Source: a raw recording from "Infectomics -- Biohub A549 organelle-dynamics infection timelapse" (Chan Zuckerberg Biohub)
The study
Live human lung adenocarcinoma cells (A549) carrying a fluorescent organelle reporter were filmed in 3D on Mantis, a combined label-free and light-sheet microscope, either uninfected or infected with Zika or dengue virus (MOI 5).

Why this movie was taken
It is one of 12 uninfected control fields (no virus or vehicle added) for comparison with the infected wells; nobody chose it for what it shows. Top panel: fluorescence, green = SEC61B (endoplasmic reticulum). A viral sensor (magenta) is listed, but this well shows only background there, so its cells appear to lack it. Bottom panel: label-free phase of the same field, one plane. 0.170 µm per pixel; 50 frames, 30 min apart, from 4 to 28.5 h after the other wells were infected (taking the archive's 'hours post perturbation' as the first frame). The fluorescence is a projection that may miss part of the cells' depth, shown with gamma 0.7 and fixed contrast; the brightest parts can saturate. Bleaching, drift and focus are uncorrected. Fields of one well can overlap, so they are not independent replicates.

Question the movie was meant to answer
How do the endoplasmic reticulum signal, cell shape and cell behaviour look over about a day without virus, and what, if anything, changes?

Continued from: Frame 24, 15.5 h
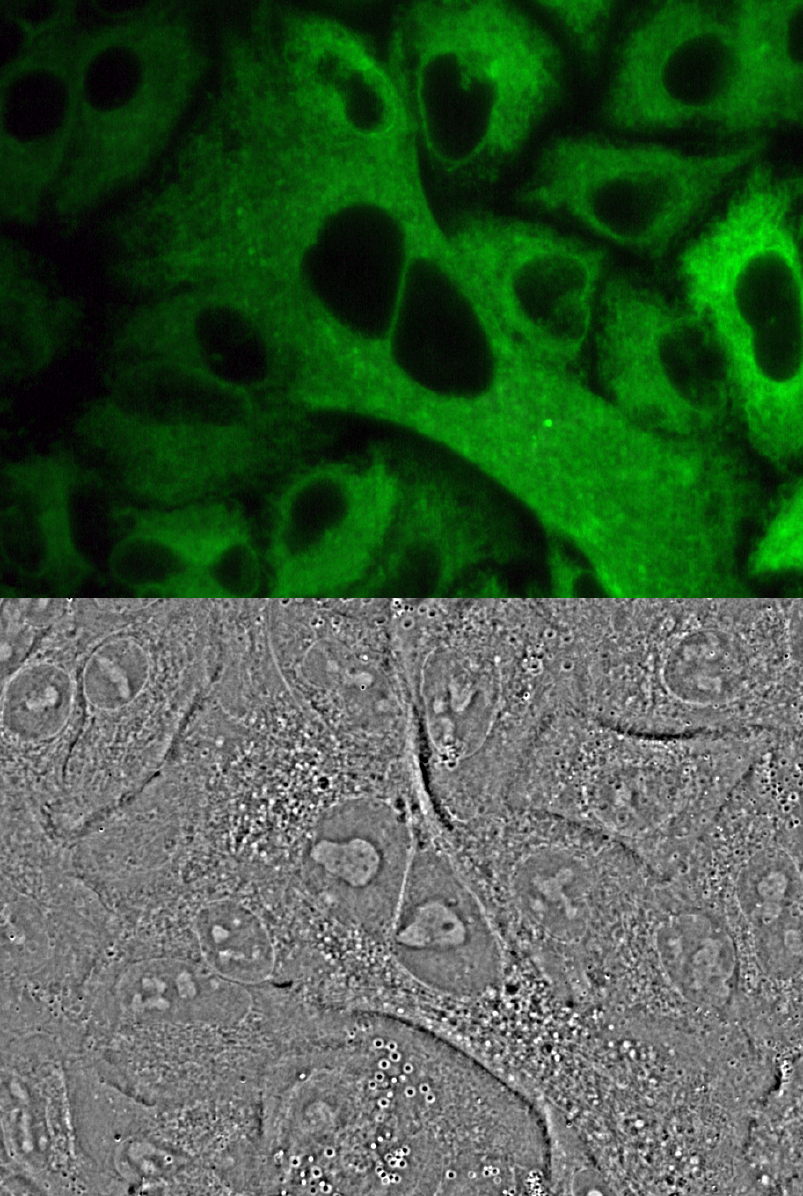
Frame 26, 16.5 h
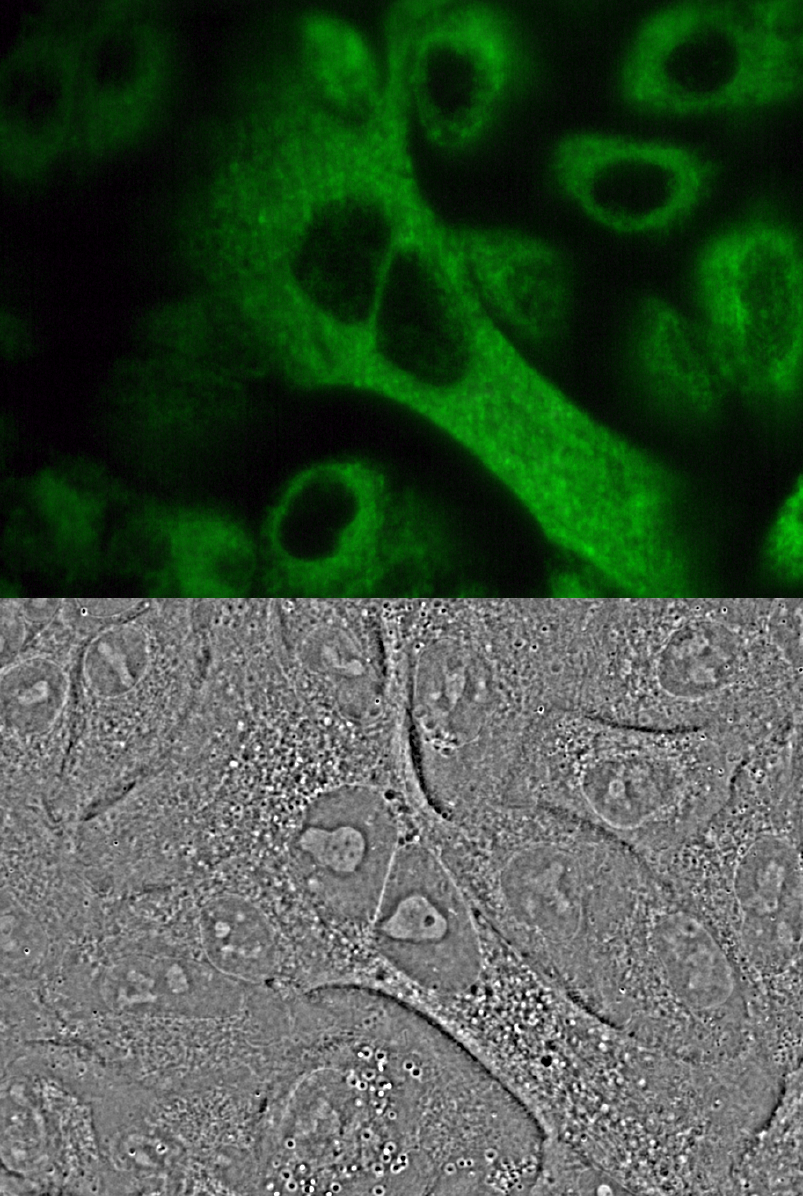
The layer stays in interphase. The apparent loss of ER by 16.5 h is probably a higher sampling depth again, because phase shows the same broadly spread cells with intact nucleoli. The fading therefore reads out cell height: flat margins and the thin cells at the left drop out, while the thick binucleate cell and tall perinuclear ER in a few neighbours persist. Fine SEC61B texture now covers the two large nuclei, as expected near the top of their envelopes.

The two newest daughters show this first, with a mesh over their nuclei at 16 h while the large nuclei are still clear. They are probably lower, and at least some earlier "folds" may be ER or upper envelope lying over the nucleus.

The binucleate cell's lower arm gains a sharper phase edge facing these daughters, and its granules look more crowded, consistent with its right margin drawing in and thickening. Its paired nuclei slip back only about 1-2 µm relative to the rest of the field, so their movement toward the arm has at least paused. The bright punctum is no longer visible, possibly out of depth.

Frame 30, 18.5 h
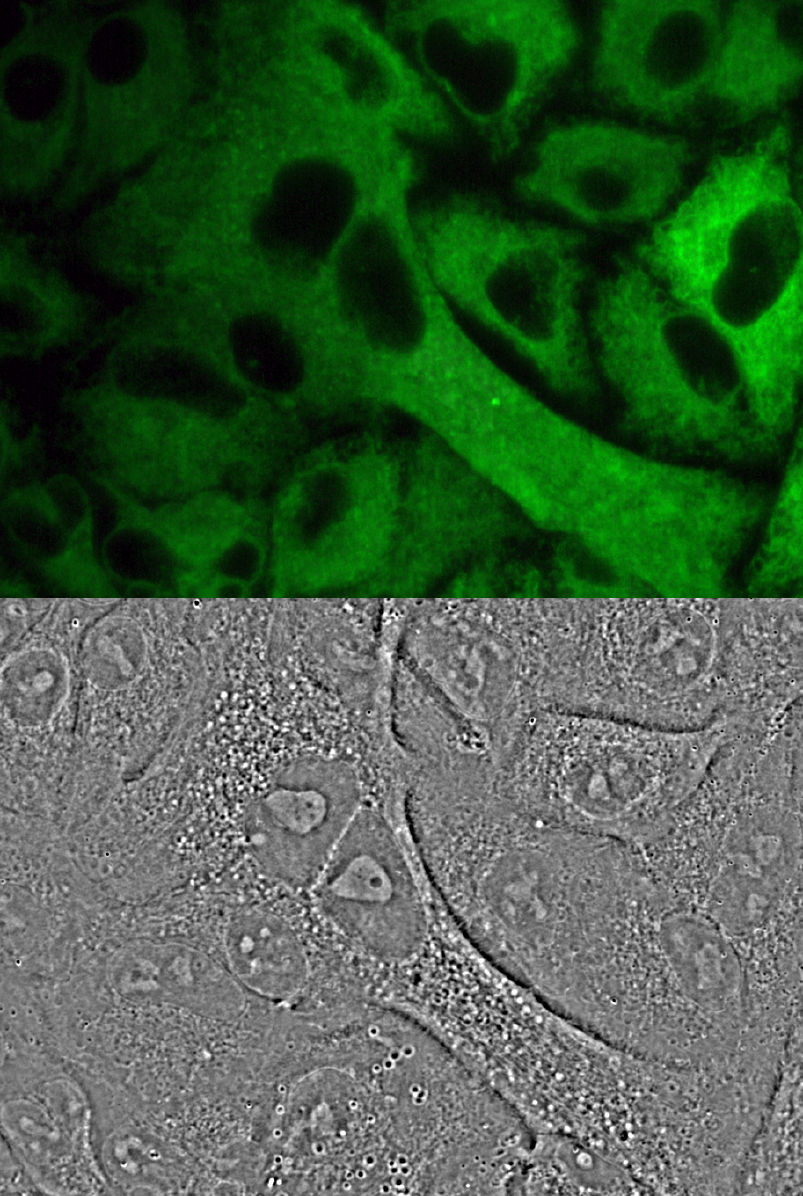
The newest daughters now look like ordinary interphase cells. Once the sampling depth drops back by 18.5 h, SEC61B outlines one smooth oval ER-free nucleus in the right-hand daughter and one mostly open space in the other, where mesh had covered both at 17-18 h. The claim that folds persisted for at least 5 h after division is therefore weakened: much of that mesh was probably ER and upper envelope lying over low nuclei. Thin lacy margins also return around neighbours, following the deepest fading at 17 h, so the layer had not lost its ER. A punctum reappears in the binucleate cell's arm, consistent with the earlier one having been out of depth.

The real movement is in the binucleate cell. Its paired nuclei travel roughly 7-9 µm away from the lower arm, reversing their earlier drift, while the arm's right margin draws inward with a thick phase edge. Actomyosin contraction and cytoskeletal pulling on both nuclei could explain this. No cell visibly enters mitosis.

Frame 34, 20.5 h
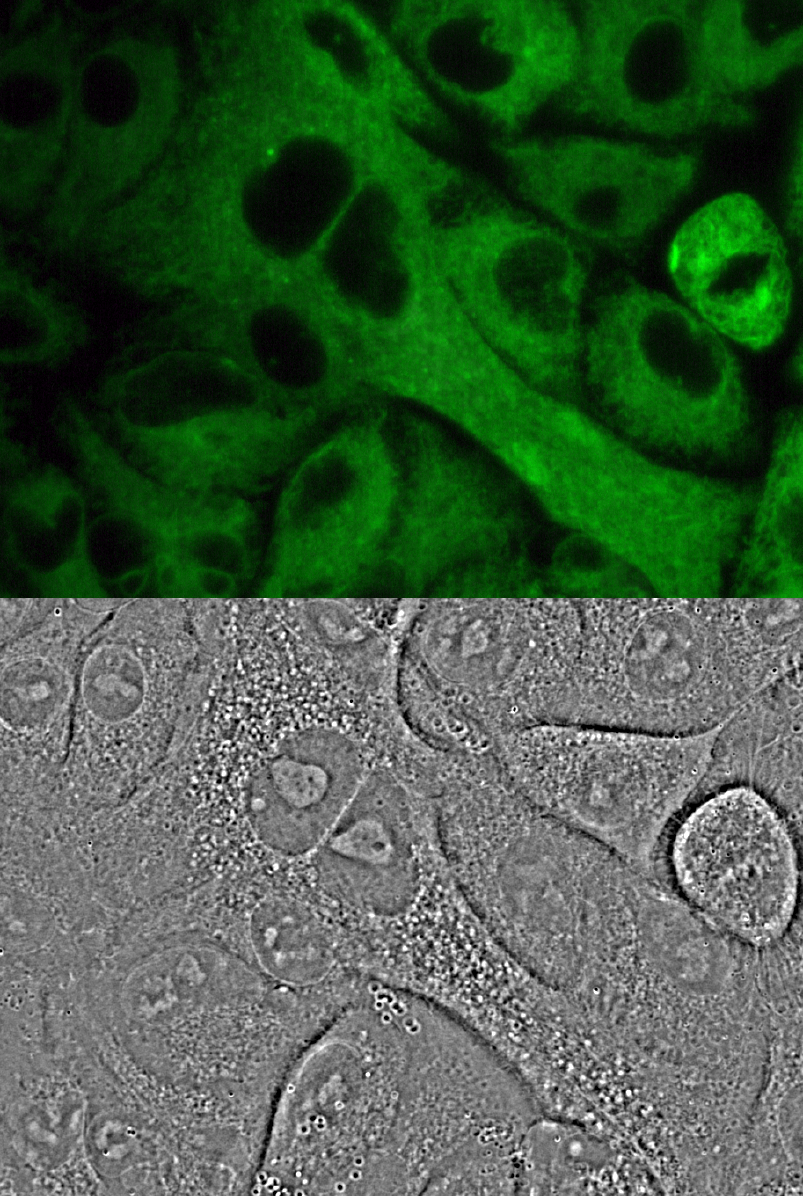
The bright right-hand cell has entered mitosis, the fourth in this field, and has probably reached prometaphase or metaphase. At 20 h it was spread, with a smooth, indented ER-free nucleus. By 20.5 h it is rounded and thick-edged in phase, with fine retraction fibres around it and gaps opening to its neighbours. SEC61B now forms curved layers around a narrow, oblique ER-free slit about 10 µm long, as expected where chromosomes and spindle exclude ER after envelope breakdown; division must confirm this. Before rounding, its nucleus turned through roughly 50° between 18.5 and 20 h, possibly driven by microtubule motors.

The binucleate cell's paired nuclei travel about 4-5 µm further from its arm. By 20-20.5 h the gap beside the arm has largely closed and its phase edge softened, suggesting that contractile tension there eased or the neighbour respread.

The left newest daughter shows two lobes at 19.5 h and an indentation afterwards, so calling its nucleus mostly open understated a probable real fold.

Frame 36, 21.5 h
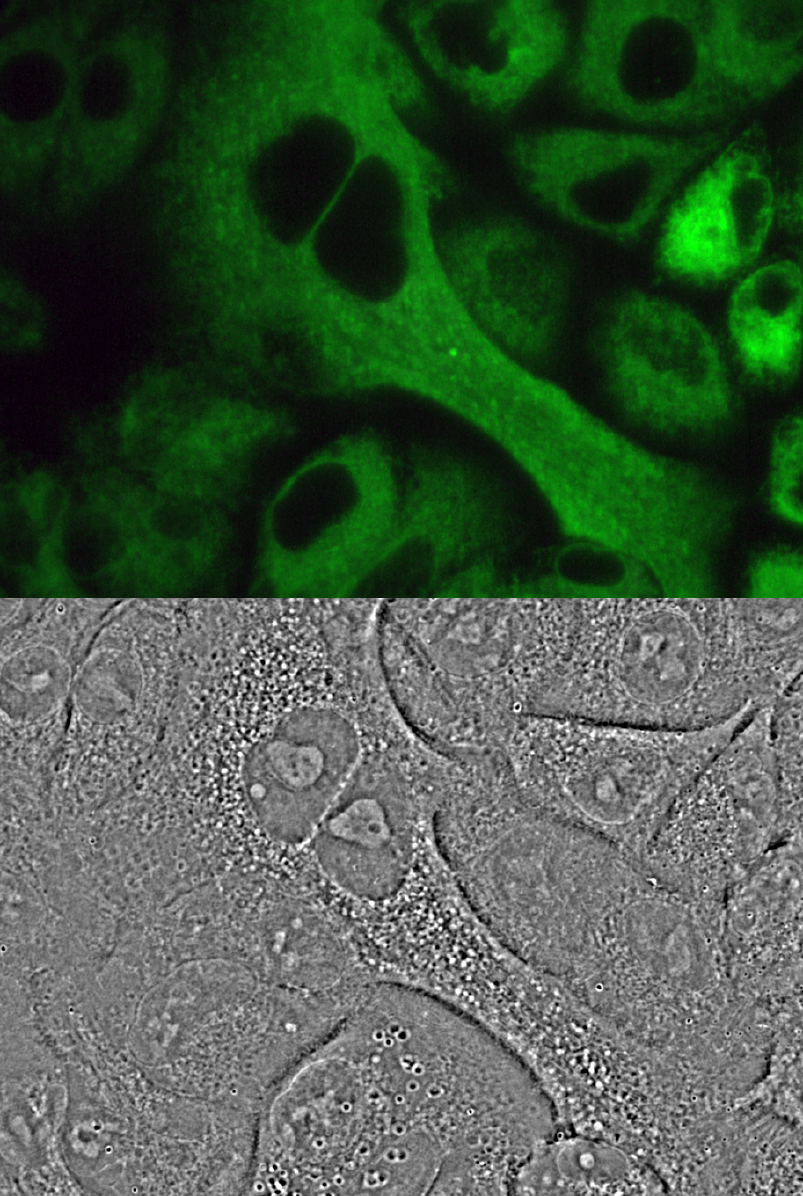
The fourth dividing cell has completed chromosome separation and furrowing, and its daughters are rebuilding nuclei and respreading. By 21 h two separate daughters replace the rounded cell. They lie along an axis roughly perpendicular to the earlier ER-free slit, as expected if the slit marked a metaphase plate, so metaphase now seems likelier than prometaphase.

SEC61B outlines a lobed ER-free compartment with a small round neighbour in the upper daughter at 21 h, then one elongated space with a thin rim at 21.5 h. The lower daughter's spaces similarly give way to one main compartment. This could be early nuclear lobes merging or rounding out, though a shifted sampling depth could hide small ones. Phase edges soften as both flatten, with bright ER massed beside each nucleus.

Below them, a cell cut by the right border may be entering mitosis. It was spread around an ER-free nucleus at 21 h, but by 21.5 h its body has drawn in to a thick edge, with probable retraction fibres over the ground it left. Too little of it is in view to tell rounding from simple retraction.

The binucleate cell's paired nuclei move another 2-4 µm from the arm. Flat neighbours fade again while their phase outlines persist, consistent with a higher sampling depth rather than ER loss.

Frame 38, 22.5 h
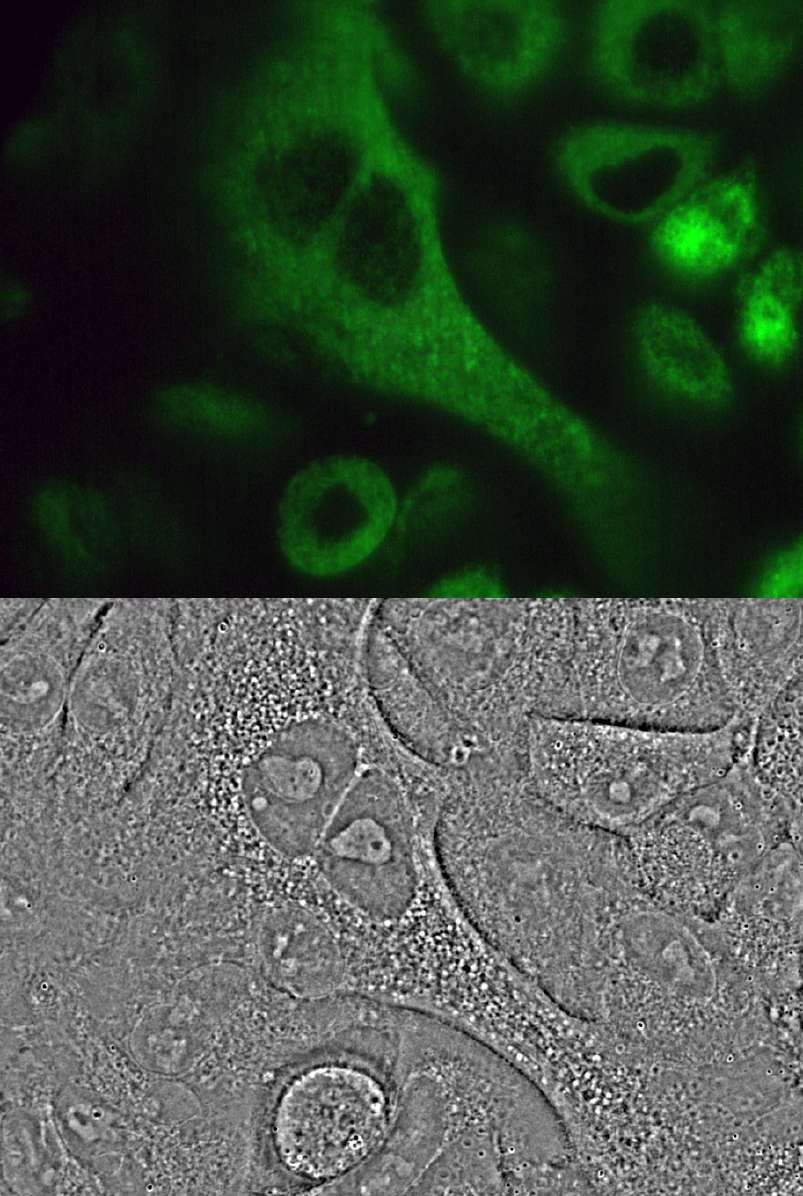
The cell below the binucleate cell's arm has very probably entered mitosis, the fifth in this field. At 21.5 h it was still broad, with a smooth oval ER-free nucleus. By 22 h it has rounded into a thick-edged oval, and SEC61B membranes form jagged folds and strands around an irregular ER-free space, as expected near envelope breakdown in prometaphase. By 22.5 h it is nearly circular and its ER forms a broad ring around one compact central space. This fits gathered chromosomes and spindle excluding ER, perhaps a metaphase plate seen end-on, though the sampled height has also changed. No furrow is visible, so division remains to be confirmed.

The upper daughter of the fourth division shows nucleolus-like bodies by 22.5 h, consistent with nucleolar reassembly, while bright ER still crowds one side of its nucleus.

The binucleate cell's nuclei slip about 2 µm back toward the arm, ending their steady retreat. Mesh over both and fading flat neighbours again fit higher sampling, since phase shows them intact.

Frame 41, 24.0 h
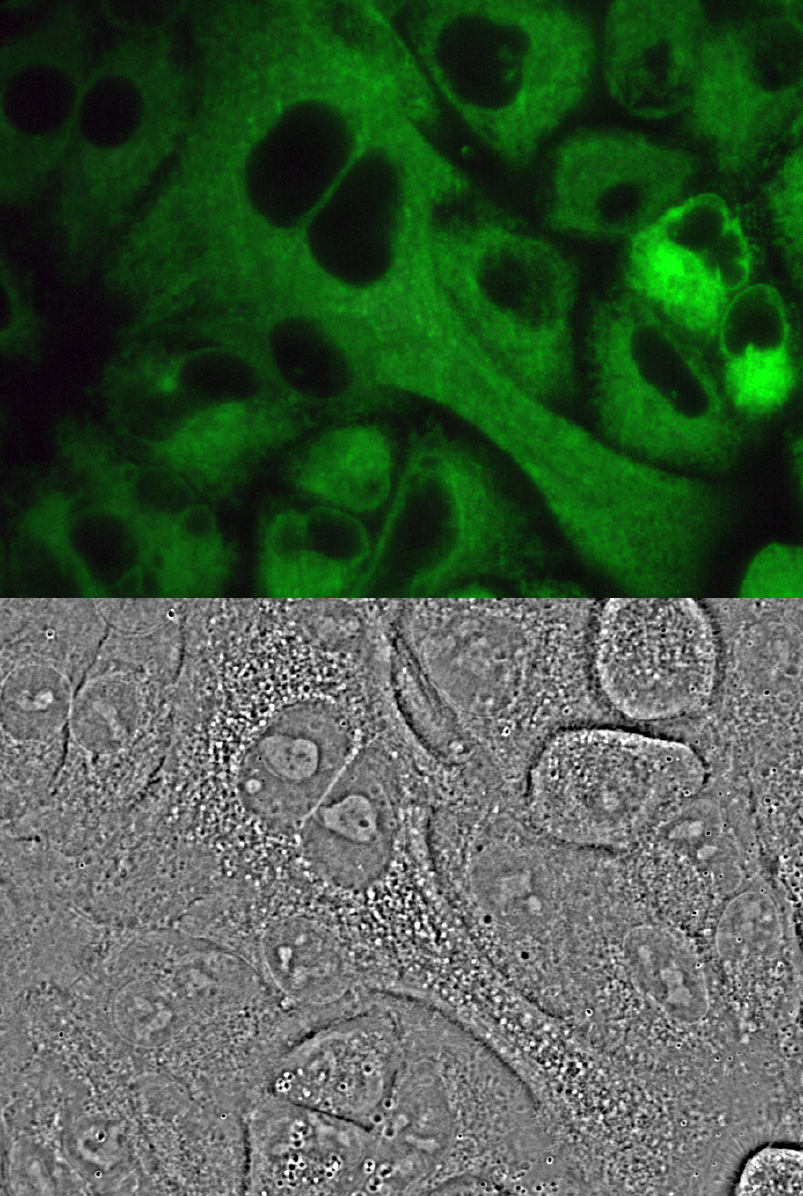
The fifth dividing cell has completed chromosome separation and furrowing. At 23 h two rounded daughters lie side by side, each with a slit-like ER-free space, as expected where compact chromosomes exclude ER. Their side-by-side arrangement weakens my suggestion of a metaphase plate seen along the spindle axis at 22.5 h, unless the spindle later turned. By 24 h both have broadened and phase edges soften, consistent with respreading; refractile vesicles or droplets cluster inside.

A sixth cell, at the upper right, has probably entered mitosis. Its nucleoli are clear at 23.5 h, but by 24 h it is a thick-edged, granular oval, and SEC61B strands cross an irregular ER-free space, fitting envelope breakdown. The neighbour below also rounds its margins, but a faint nucleolus remains, so contraction is equally possible. A cell at the lower right corner, still flat at 23.5 h, is also rounded and thick-edged by 24 h, with probable retraction fibres beside it, as at mitotic entry.

With lower sampling at 24 h, the fourth division's upper daughter still shows several nuclear lobes, so any early merging was incomplete. The binucleate cell's nuclei move about 4 µm away from the arm again.

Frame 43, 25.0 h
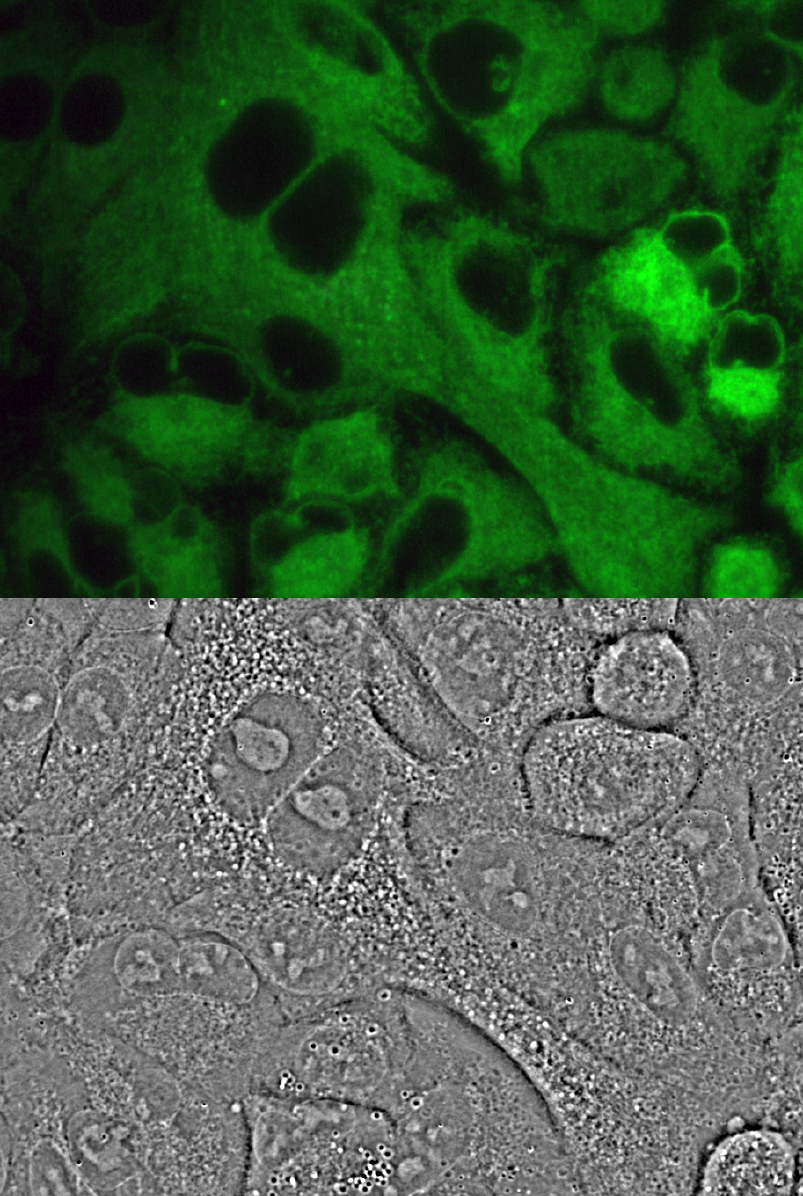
The sixth mitotic cell has divided. By 24.5 h two smaller, thick-edged cells replace its oval, one partly cut off by the top border. SEC61B forms a ring around a dim centre in the better-framed daughter at 25 h, but no distinct nucleus is resolved, so nuclear rebuilding is probably still early. The neighbour below keeps a faint nucleolus and broadens again, so transient contraction and a slow mitotic entry both remain possible. At the lower right corner, the cell that rounded at 24 h is still rounded at 24.5 h, and by 25 h a smaller granular body with blebs on its edge lies there. It is probably a daughter just after furrowing, with its sister out of view.

In the fourth division's upper daughter, ER membrane encloses two well-rimmed compartments, while the lower daughter's nucleus is notched. Lobing therefore persists about 4 h after furrowing, with nucleoli already present. An interphase cell at the left also shows two nuclear lobes or abutting nuclei, each with nucleoli, so irregular nuclei occur without virus.

The binucleate cell's paired nuclei move roughly 2-4 µm further from the arm relative to neighbouring nuclei.

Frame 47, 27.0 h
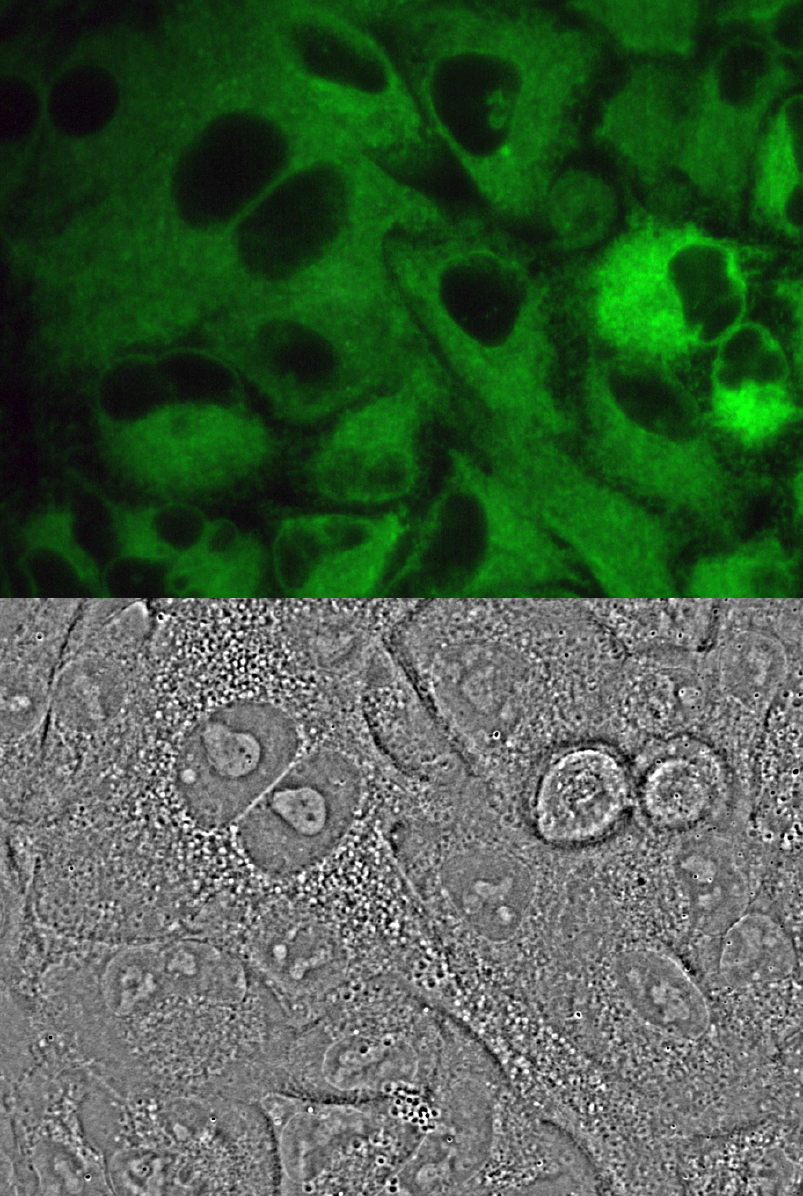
The neighbour below the sixth division has divided too. It drew in over about two hours before becoming a sphere at 26 h, unlike the half-hour rounding of earlier cells. By 26.5 h it had two round daughters, still thick-edged at 27 h, so respreading has barely begun. The sixth division's better-framed daughter has flattened by 27 h and shows nucleolus-like bodies, consistent with early G1.

The lower right corner cell gains an off-centre ER-free compartment by 25.5 h and flattens by 26 h, as a newly divided daughter does, though its division lay mostly out of view. Another cell, cut by the right border, rounds to a thick edge with retraction fibres at 25.5 h and is blebbed at 26 h. By 27 h it spreads again beside an ER-free nucleus, so it too probably divided.

In the fourth division's upper daughter, SEC61B outlines one large, notched compartment at 27 h where there were two at 25 h. This suggests lobes joined about 6 h after furrowing, though sampling depth varied and 26.5 h was defocused. The fifth division's better-framed daughter has a deeply cleft nucleus at 25.5-26 h, so lobing is not peculiar to one division.

The binucleate cell's nuclei move roughly 4-5 µm further from the arm, whose edge softens as the adjoining gap closes.

